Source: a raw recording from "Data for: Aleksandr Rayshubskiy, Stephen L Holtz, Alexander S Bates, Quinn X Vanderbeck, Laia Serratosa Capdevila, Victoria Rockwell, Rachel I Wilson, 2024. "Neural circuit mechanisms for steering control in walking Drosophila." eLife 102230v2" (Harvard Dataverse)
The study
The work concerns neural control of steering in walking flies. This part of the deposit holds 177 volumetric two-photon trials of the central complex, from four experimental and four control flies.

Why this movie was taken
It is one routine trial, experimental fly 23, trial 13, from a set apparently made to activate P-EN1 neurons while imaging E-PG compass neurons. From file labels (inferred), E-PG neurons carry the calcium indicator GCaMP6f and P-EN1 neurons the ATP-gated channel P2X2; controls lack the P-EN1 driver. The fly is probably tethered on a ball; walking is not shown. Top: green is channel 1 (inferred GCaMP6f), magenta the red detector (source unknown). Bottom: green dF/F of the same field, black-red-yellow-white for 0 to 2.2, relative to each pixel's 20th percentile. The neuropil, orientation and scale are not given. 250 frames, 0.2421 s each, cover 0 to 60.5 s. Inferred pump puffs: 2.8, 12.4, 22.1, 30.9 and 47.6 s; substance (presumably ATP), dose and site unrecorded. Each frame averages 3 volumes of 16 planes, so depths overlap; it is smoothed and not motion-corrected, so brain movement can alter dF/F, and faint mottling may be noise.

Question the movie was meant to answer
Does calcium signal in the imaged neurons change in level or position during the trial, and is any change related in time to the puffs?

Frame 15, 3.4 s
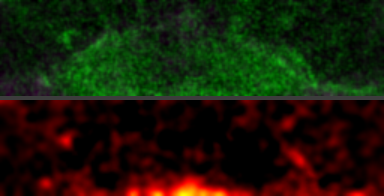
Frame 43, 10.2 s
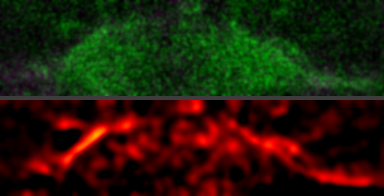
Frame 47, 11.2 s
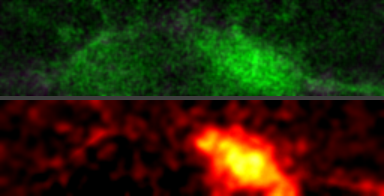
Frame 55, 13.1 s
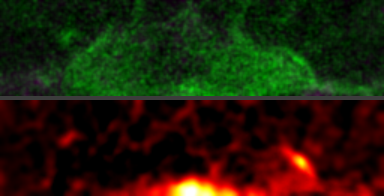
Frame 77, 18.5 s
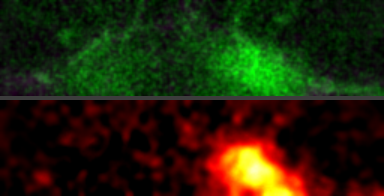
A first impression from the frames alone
Every inferred puff is followed within about 0.5 s by activity at one fixed site, while the near lobe quiets. Frames: the midline-edge patch appears after all five inferred puffs (clear at 3.4, 12.9-13.6, 22.4, 31.3 and 48.4 s) and is never that strong otherwise. At 12.4-12.9 s and about 47.6-48.0 s, a strongly active near lobe collapses as the patch rises, with no clear peak crossing the space between. Before the other three puffs the near lobe was already falling. Knowledge: in ring models, strong local drive can make a bump jump to a new site, whereas turning input slides it through neighbours. Inference: the puff may write a fixed bump position (local P-EN1 drive onto E-PG cells plus inhibition of the old bump) instead of adding a rotation to the current one. The edge was faintly active just before the 22.1 s puff, puff times are inferred, and a jump could hide in the cut-off ring.

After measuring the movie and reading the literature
Puffs send the compass bump to one spot
In all 20 brief puffs checked in three flies, the fly's internal compass signal moved within about a second to the same limited stretch of the ring, largely regardless of where it was before, an effect the source paper already describes.

Two tests are missing: no driver-less control with known puff times could be examined, and the lower ring is outside the field. So this report shows where the compass signal goes after a puff, not what causes it.

The movie images E-PG compass neurons in a fly whose P-EN1 cells, which update heading, carry an ATP-gated channel. The first reader saw activity at one site after every puff and proposed that the puff writes a fixed position.

The site is real. The midline-edge patch follows 5 of 5 pulses (dF/F 1.28-2.32, at most 0.53 otherwise), with half-rise at 0.33-0.43 s. Brain movement does not account for it. The near-lobe collapse is weaker than described: only 1 of 5 puffs met a strongly active lobe, and the patch was faintly rising before the 22.1 s puff. The patch is brief; the far lobe is active next after 4 of 5 puffs.

Alone, this movie cannot separate a fixed target from a fixed turn, because the bump had been in the near lobe before all five puffs. Three more movies help. Over 20 puffs in three flies, the lower sector beat its non-puff maximum at 19, and 18 fit a fixed target better than a fixed shift. In fly 19 trial 15, starts of -107, 163, -90, 92 and 143 degrees all end at 54-78 degrees. Clustering exceeds that at random times in each of four movies (P 0.0003-0.005). Moving the ring centre or rescaling sectors keeps the order, so cropping is unlikely to create it, although cropping compresses angles.

One movie dissents in part. In fly 22 the final position spans 27-74 degrees and follows the start (correlation 0.92, P 0.003): partial overwrite, or leftover calcium of the old bump. Whether the bump jumps or slides quickly is also open, since each frame averages three volumes.

The likely cause is that the pipette drives the same P-EN1 cells each time, exciting one part of the ring while competition quiets the rest; this mechanism is inferred. The source paper already reports it: ATP was placed in the protocerebral bridge, "the bump tended to jump to the same location in every trial", and puffs were hand-timed for large jumps, which explains the regular starting place here. Its driver-less flies jumped only rarely. Stimulating E-PG cells directly also moves the bump to the stimulated site, as described in PMC9286743. The finding is genuine, mostly rightly read, and not new.

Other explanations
(1) Fixed rotation. The main movie alone cannot reject it. Against: 18 of 20 puffs fit a fixed target better, and shifts take both signs within fly 19 and within fly 22. For: the start-dependence in fly 22, which is partial. About 4%.
(2) Movement or pressure artefact. Against: little shift at 3 of 5 puffs, large movements without a patch, old bump vanishes, red rises little at most puffs. For: red rose by 2.6 SD after one fly19 t15 puff and by 1.0-1.3 SD after three others; the paper's pipette contained a red dye. About 1%.
(3) Coincidence with spontaneous bump movement: permutation P 0.0003-0.005 per movie. Puffs were hand-timed, so random times are not a perfect null. About 1%.
(4) The fly turns to the puff and the bump follows. Walking is not shown; the paper puts turns 1.0-1.5 s after the jump. About 2%.
(5) ATP acting without P-EN1. Not testable here; the paper's driver-less flies jumped only rarely. About 2%.

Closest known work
PMC12279373 (opened by passages): nearest, same data, states the same effect in words. Left as extra: circular statistics on 20 puffs and a weak dependence on starting phase in one movie.
PMC9286743 (opened by passages): cites Kim et al. 2017 for bump jumps to a locally stimulated E-PG site; its model turns slides into jumps near 90 deg. Same principle; differs in driving the compass cells directly and in the bump then staying.
PMC5440168 (opened by passages): P-EN circuit for angular velocity; no P2X2 passage found.
PMC10881397 (opened by passages): ATP/P2X2 in the bridge, but in PFL2 cells.
Green et al. 2019 (PMC7688015) and Green et al. 2017 (PMC6320684): not available. The source cites the 2019 paper for the method and for bump jumps; what I recall of the 2017 paper, local P-EN stimulation moving the bump predictably, is only a lead.

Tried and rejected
Motion and red artefact as cause of the patch: rejected, with the red exceptions listed under rivals. My first draft gave wrong old-bump values for the coexistence frame in fly19 t15 (correct: 0.6-0.75) and treated it as evidence of a jump; withdrawn. My first draft also used pooled R of shift (0.19) across flies, which mixes flies; replaced by per-fly tests. Ring centres set by eye: moved by 12 and 10 px, the order of R post and R shift held in 9 of 9 for each movie, though in the main movie R post fell to 0.80 for some centres. fly19 t11 as no-puff control: no tissue, discarded. The lateral arc (x288-312) that rises with the patch (up to 1.2) is unresolved. Return to the starting place at 4-6 s was inconsistent (R late-pre 0.38-0.75, excluding t15, where one puff was too late).

